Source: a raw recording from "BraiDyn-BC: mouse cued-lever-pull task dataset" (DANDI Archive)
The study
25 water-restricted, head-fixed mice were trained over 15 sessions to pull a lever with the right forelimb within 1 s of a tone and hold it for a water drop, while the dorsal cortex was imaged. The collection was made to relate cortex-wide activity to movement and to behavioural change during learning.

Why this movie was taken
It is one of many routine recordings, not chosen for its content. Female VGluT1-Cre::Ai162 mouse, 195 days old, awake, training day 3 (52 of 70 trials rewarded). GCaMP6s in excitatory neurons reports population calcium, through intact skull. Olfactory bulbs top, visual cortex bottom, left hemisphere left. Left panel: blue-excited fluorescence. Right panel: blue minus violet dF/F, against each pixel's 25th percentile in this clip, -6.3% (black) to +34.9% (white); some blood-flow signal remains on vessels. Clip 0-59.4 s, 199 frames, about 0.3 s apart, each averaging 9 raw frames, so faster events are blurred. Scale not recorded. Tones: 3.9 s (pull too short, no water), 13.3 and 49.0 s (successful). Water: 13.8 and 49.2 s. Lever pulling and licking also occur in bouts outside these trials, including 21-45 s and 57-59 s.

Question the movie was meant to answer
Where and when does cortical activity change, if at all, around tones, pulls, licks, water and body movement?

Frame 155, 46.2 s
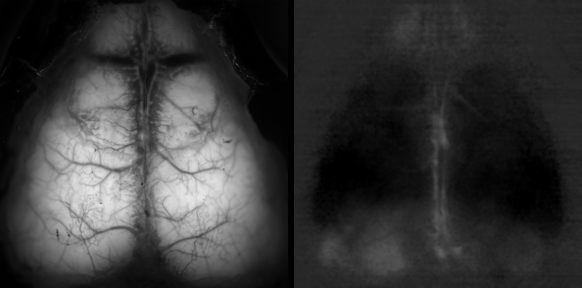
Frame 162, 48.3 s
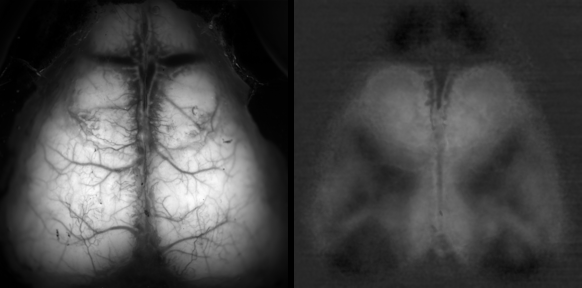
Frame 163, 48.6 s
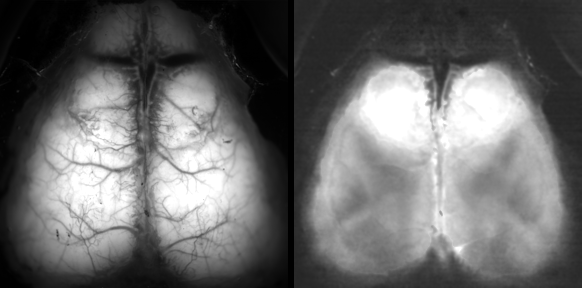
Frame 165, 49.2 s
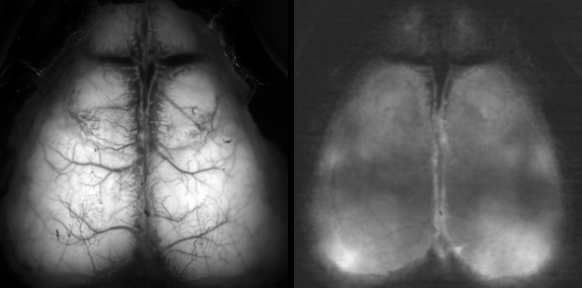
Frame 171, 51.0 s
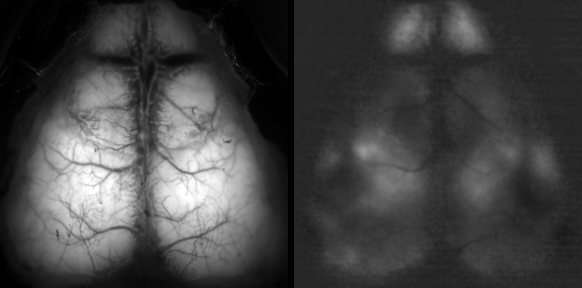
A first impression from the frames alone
Very large, brief, symmetrical frontal burst at 48.6 s, before the tone. Seen: frontal cortex rises from about 10% to the top of the display scale within one 0.3 s sample. It is well below that by 49.2 s, while other frontal peaks in the clip reach about 15-20% and last longer. The active zone has a rather sharp posterior edge on both sides. Known from the notes: the tone comes at 49.0 s, the first lick at 48.7 s and the pull at 49.1 s, and similar bursts occur in this mouse at rest. Inference: excitatory neurons fire one highly synchronous volley, either spontaneous (possibly epileptiform) or an extreme lick-initiation volley. If spontaneous bursts occur in this line, they would contaminate averages around licks and tones across the dataset.

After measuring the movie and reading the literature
Brief, huge synchronous bursts in one mouse's cortex
One mouse in a public brain-imaging dataset shows 12 very large, roughly half-second, two-sided bursts of cortical activity in three one-minute clips, 7 of them with no lick or lever pull starting within half a second; they resemble abnormal bursts known from other calcium-indicator mouse lines, which the dataset paper says its animals did not show, but no electrical recording is available to prove that they are abnormal.

The decisive test, a field potential from frontal cortex, cannot be run here; nor can full-rate imaging, face video or a rest session of another mouse. So what is shown is large synchronous calcium bursts in one mouse; that they are interictal-like is inferred.

At 48.6 s excitatory neurons in both hemispheres of this mouse gave one brief volley, strongest in medial frontal cortex: 2%, 10%, then at least 34% in successive 0.3 s frames, with half width 0.67 s. The peak is clipped by the display, so 34% is a minimum. Movement, illumination and blood-flow correction do not explain it. Averaging nine raw frames could only blur and shrink such an event; it hides the true duration. Each clip is a one-minute excerpt, so rates may not represent sessions.

The event alone is ambiguous: it begins just before a lick, in a high-movement bin. The class is clearer. This mouse has 12 such bursts in 3 of 3 clips; three other mice have none. Repeat counts shift with cut-off (5-8 and 3-7), and one other mouse gives one event at the loosest cut. Seven of the 12 have no lick or pull onset within 0.5 s, including all five at rest, three of which swept 94-100% of cortex. As a partial stand-in for missing rest controls I compared low-movement time: 9 bursts in 56 s here, none in 46 s of the other three mice. That is still one affected animal.

Evidence against: footprints vary widely; the rate, about 0.07 Hz, is below the published one; the undershoot afterwards is not specific; and 4 of 7 task bursts precede a lick onset, above chance (p = 0.01, tested after looking), so some may belong to action initiation. But only 1 of 12 and 3 of 15 lick bouts carry a burst, and bout length does not predict height. I put pathological synchrony at 65%, a normal quiet-wake event at 20%.

The nearest paper I opened, Steinmetz et al. (PMC5604087), describes such events in other GCaMP6 lines and ties them to field-potential spikes. What remains as new is one VGluT1-Cre::Ai162 mouse, in a dataset whose paper says its animals showed no aberrant short, large events. I could not see its Fig. S2, nor open the source's reference on the Ai162 line, which may already cover this. Analyses of this mouse should check for the bursts; I make no claim about the other 21 mice of the dataset that I did not see.

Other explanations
Normal synchronous event of quiet or drowsy wakefulness, K-complex-like (about 20%). FOR: 9 of 12 events in low-movement bins; variable footprint; midline frontal-retrosplenial precursor in some. AGAINST: prominences up to 35-40%; 0 events in 46 s of low-movement time in three other mice. Not excluded: no other mouse was seen in a rest session, and arousal was not measured.
Lick or pull initiation volley (about 12% as account of the class; about 35% that it contributes to the 48.6 s event). FOR: 4 of 7 task events precede licks. AGAINST: 7 of 12 events have no lick or pull onset near; 1 of 12 lick bouts in the main clip and 3 of 15 on day 1 carry one; height does not follow bout length (about 7% for the 5 s bout from 13.9 s, 9% from 56.9 s, 34% from 48.7 s). Lick vigour itself was not available.
Unrecorded twitch, startle or sneeze (about 3% as sole account): 2 s load means could hide a twitch.
Optical, motion, illumination or haemodynamic artefact (<1%): checks.
Generalised seizure: no sustained discharge seen in any clip.

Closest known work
PMC5604087 (opened; Steinmetz 2017), the nearest. Same: large (>10% dF/F), brief, nearly always bilaterally symmetric, mostly anterior events, separated by prominence versus width, without obvious behavioural signs. Differs: mainly Emx1-Cre;Ai93 (full-hemisphere, 30/32 with either tTA driver); Slc17a7-Cre;Camk2a-tTA;Ai93 1/5; a GCaMP6s line (Ai94) 1/4; Ai162 not in its tables; rate >0.1 Hz; confirmed with field potentials. Left as new: one VGluT1-Cre::Ai162 mouse, optical evidence only.
PMC12307678 (opened): source; denies such activity in its animals.
Ref 28 of the source, by its citation the Ai162 line: I tried PMC6086366 from memory; not in the open collection, so it may already report this in Ai162. Not tested.
PMC10998915 (abstract only): viral GCaMP6s in dentate gyrus induces seizures.
PMC8285666 (abstract only): cortical sequence before delayed licking; the ordinary motor alternative.
Searches for Ai162 with aberrant activity found no report.

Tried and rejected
Motion, illumination, saturation, violet/haemodynamic origin: rejected. Size following lick bout length: rejected. One fixed spatial template: rejected. Trait of all mice: not supported, 0 of 3 others. Post-burst undershoot as a pathological sign: rejected as non-specific. Threshold-independent count: rejected, 5-8 and 3-7 in the two repeat clips. SD-relative scaling as a sharper test: gives two events in rec_16130918, so specificity depends on absolute size. A rotational-dynamics preprint gave only its abstract.

